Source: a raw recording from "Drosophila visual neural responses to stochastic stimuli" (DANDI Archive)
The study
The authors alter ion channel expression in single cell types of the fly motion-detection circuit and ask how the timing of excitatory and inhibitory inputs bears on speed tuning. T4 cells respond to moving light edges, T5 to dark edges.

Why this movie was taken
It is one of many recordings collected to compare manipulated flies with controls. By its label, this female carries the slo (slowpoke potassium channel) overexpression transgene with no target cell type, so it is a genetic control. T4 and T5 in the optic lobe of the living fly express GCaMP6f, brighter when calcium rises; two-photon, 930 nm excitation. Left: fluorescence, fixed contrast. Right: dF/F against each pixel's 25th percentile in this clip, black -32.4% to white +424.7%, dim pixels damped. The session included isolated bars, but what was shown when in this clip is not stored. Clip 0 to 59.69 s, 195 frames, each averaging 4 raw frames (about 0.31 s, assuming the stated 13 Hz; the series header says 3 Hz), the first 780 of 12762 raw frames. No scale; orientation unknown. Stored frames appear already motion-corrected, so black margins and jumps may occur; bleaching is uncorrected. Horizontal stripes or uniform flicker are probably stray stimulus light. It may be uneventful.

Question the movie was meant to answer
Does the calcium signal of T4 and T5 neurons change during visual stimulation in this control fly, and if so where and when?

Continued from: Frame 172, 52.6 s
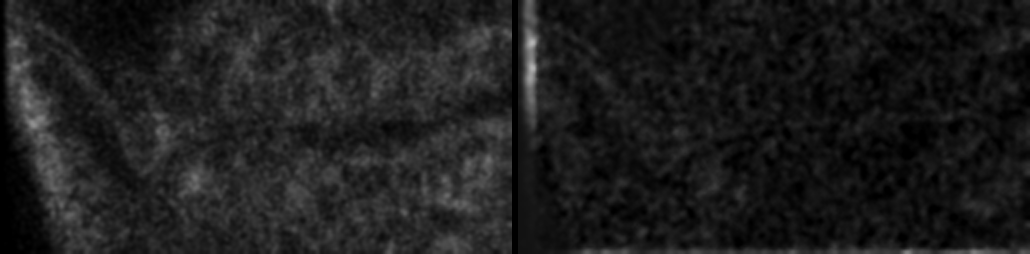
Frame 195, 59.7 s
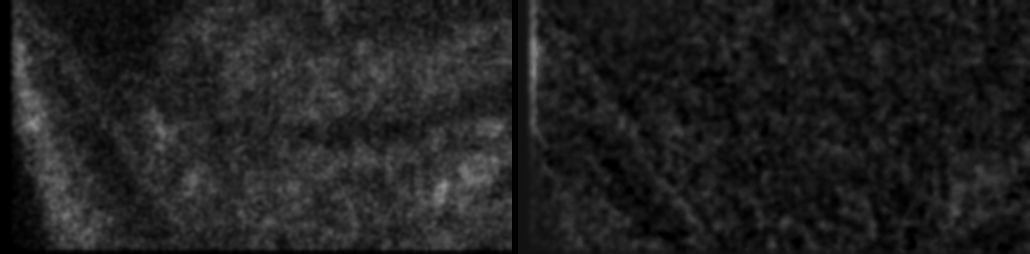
T4 and T5 processes are mostly quiet until about 57.2 s, then respond once more at the end away from the dark gap. Before this, a compact spot near the gap waxes and wanes, with its highest level near 55.5 s. It changes slowly and largely together with the curved band, so drift of position or focus probably dominates, although a weak calcium rise in the spot is possible.

At 57.5 s a hooked core and a band beside it light up at the far end, strongest at 57.8–58.2 s, with a faint glow across the dim lane. The response matches the one at 9 s in place, shape and strength, so the same terminals were probably driven again. The background begins to climb as it did then, which fits another light edge and T4. By 59.7 s only a weak residue remains, as calcium clears; the gap streaks then reflect tissue movement.

So T4/T5 calcium does change in this control fly, in brief, local and sometimes travelling responses. Nearly all fall while the background is brightening or darkening, so moving light and dark edges are their likely cause, though the stimulus record itself is missing.

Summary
T4 and T5 dendrites compare excitation and inhibition from neighbouring points in visual space; from other work, their axons carry the result to lobula plate layers tuned to different directions (PMC7069908). Here these neurons stayed near resting calcium for most of the minute, interrupted by brief, local GCaMP6f responses. Four calcium waves crossed the neuropil, each in about 2 s: two away from the dark gap (12.0–13.8 and 24.3–26.2 s) and two toward it (32.9–35.1 and 45.2–47.4 s). In mid-neuropil the waves leaving the gap ran deep on one side of the dim lane, while those approaching it hugged the lane, so neighbouring layers with opposite preferred directions probably took turns. Terminals at the far end responded more locally at 8.9–10.5, 21.5–24.6, 36.9–38.2 and 57.5–58.8 s, and weak mid-neuropil responses came near 49.2 s. Individual processes often lost most of their signal within about 0.6 s, as calcium entry stopped and GCaMP6f released calcium. The curved band responded in order along its length with the first and third waves only.

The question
The movie answers this largely. Calcium in T4/T5 processes clearly changes: 12.9, 25.2, 33.8 and 46.2 s show intense clusters in both raw signal and dF/F, while at 0.0 s and from 39 to 44.6 s the same neuropil is near rest. Sequential hand-overs many times larger than the measured tissue movement rule out shift. The unlabelled background, probably stray screen light, brightens at about 9–13, 33–38 and from 57 s and darkens at about 22–27 and 45–50 s. Apart from a tiny spot near 4.9 s, the clear responses fall in these periods. Two other control flies show waves with the same paired headings within about a second of these times, which points to a shared stimulus rather than spontaneous activity. What is not answered is the exact stimulus, because its timing is not stored. Light edges with T4 and dark edges with T5 are inferred, layers cannot be named, and one control fly says nothing about the effect of slo overexpression.

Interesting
1. The two headings use different depths: waves leaving the gap lie more than twice as far from the lane as those approaching it (12.9 and 25.2 versus 33.8 and 46.2 s). Each heading occurs once while the background brightens and once while it darkens, as expected if T4 and T5 of one preferred direction share a layer. Confidence is high for the pattern, moderate for the cause. Test: align responses to edge direction and contrast, with layer markers and T4- or T5-specific drivers.

2. The curved band lights up with the first and third waves, in opposite order along its length (12.3–12.9 and 34.2–35.1 s), but not in step with the second or fourth. Another control fly shows the same selectivity. It may be medulla layer 10, where T4 dendrites answer light edges. Its slow rise at 26–32 s, without progression, is more likely drift of focus. Confidence is moderate. Test: repeat with a T4-only driver and a calcium-insensitive red marker.

3. Far-end terminals responded alike at 9 and 58 s, both while the background was brightening, while the cores at 24.0 and 37.2 s lay nearby but not on the same spot. The stimulus sequence may have begun to repeat after about 49 s. Confidence is moderate. Test: follow the rest of the recording for the same order of responses.

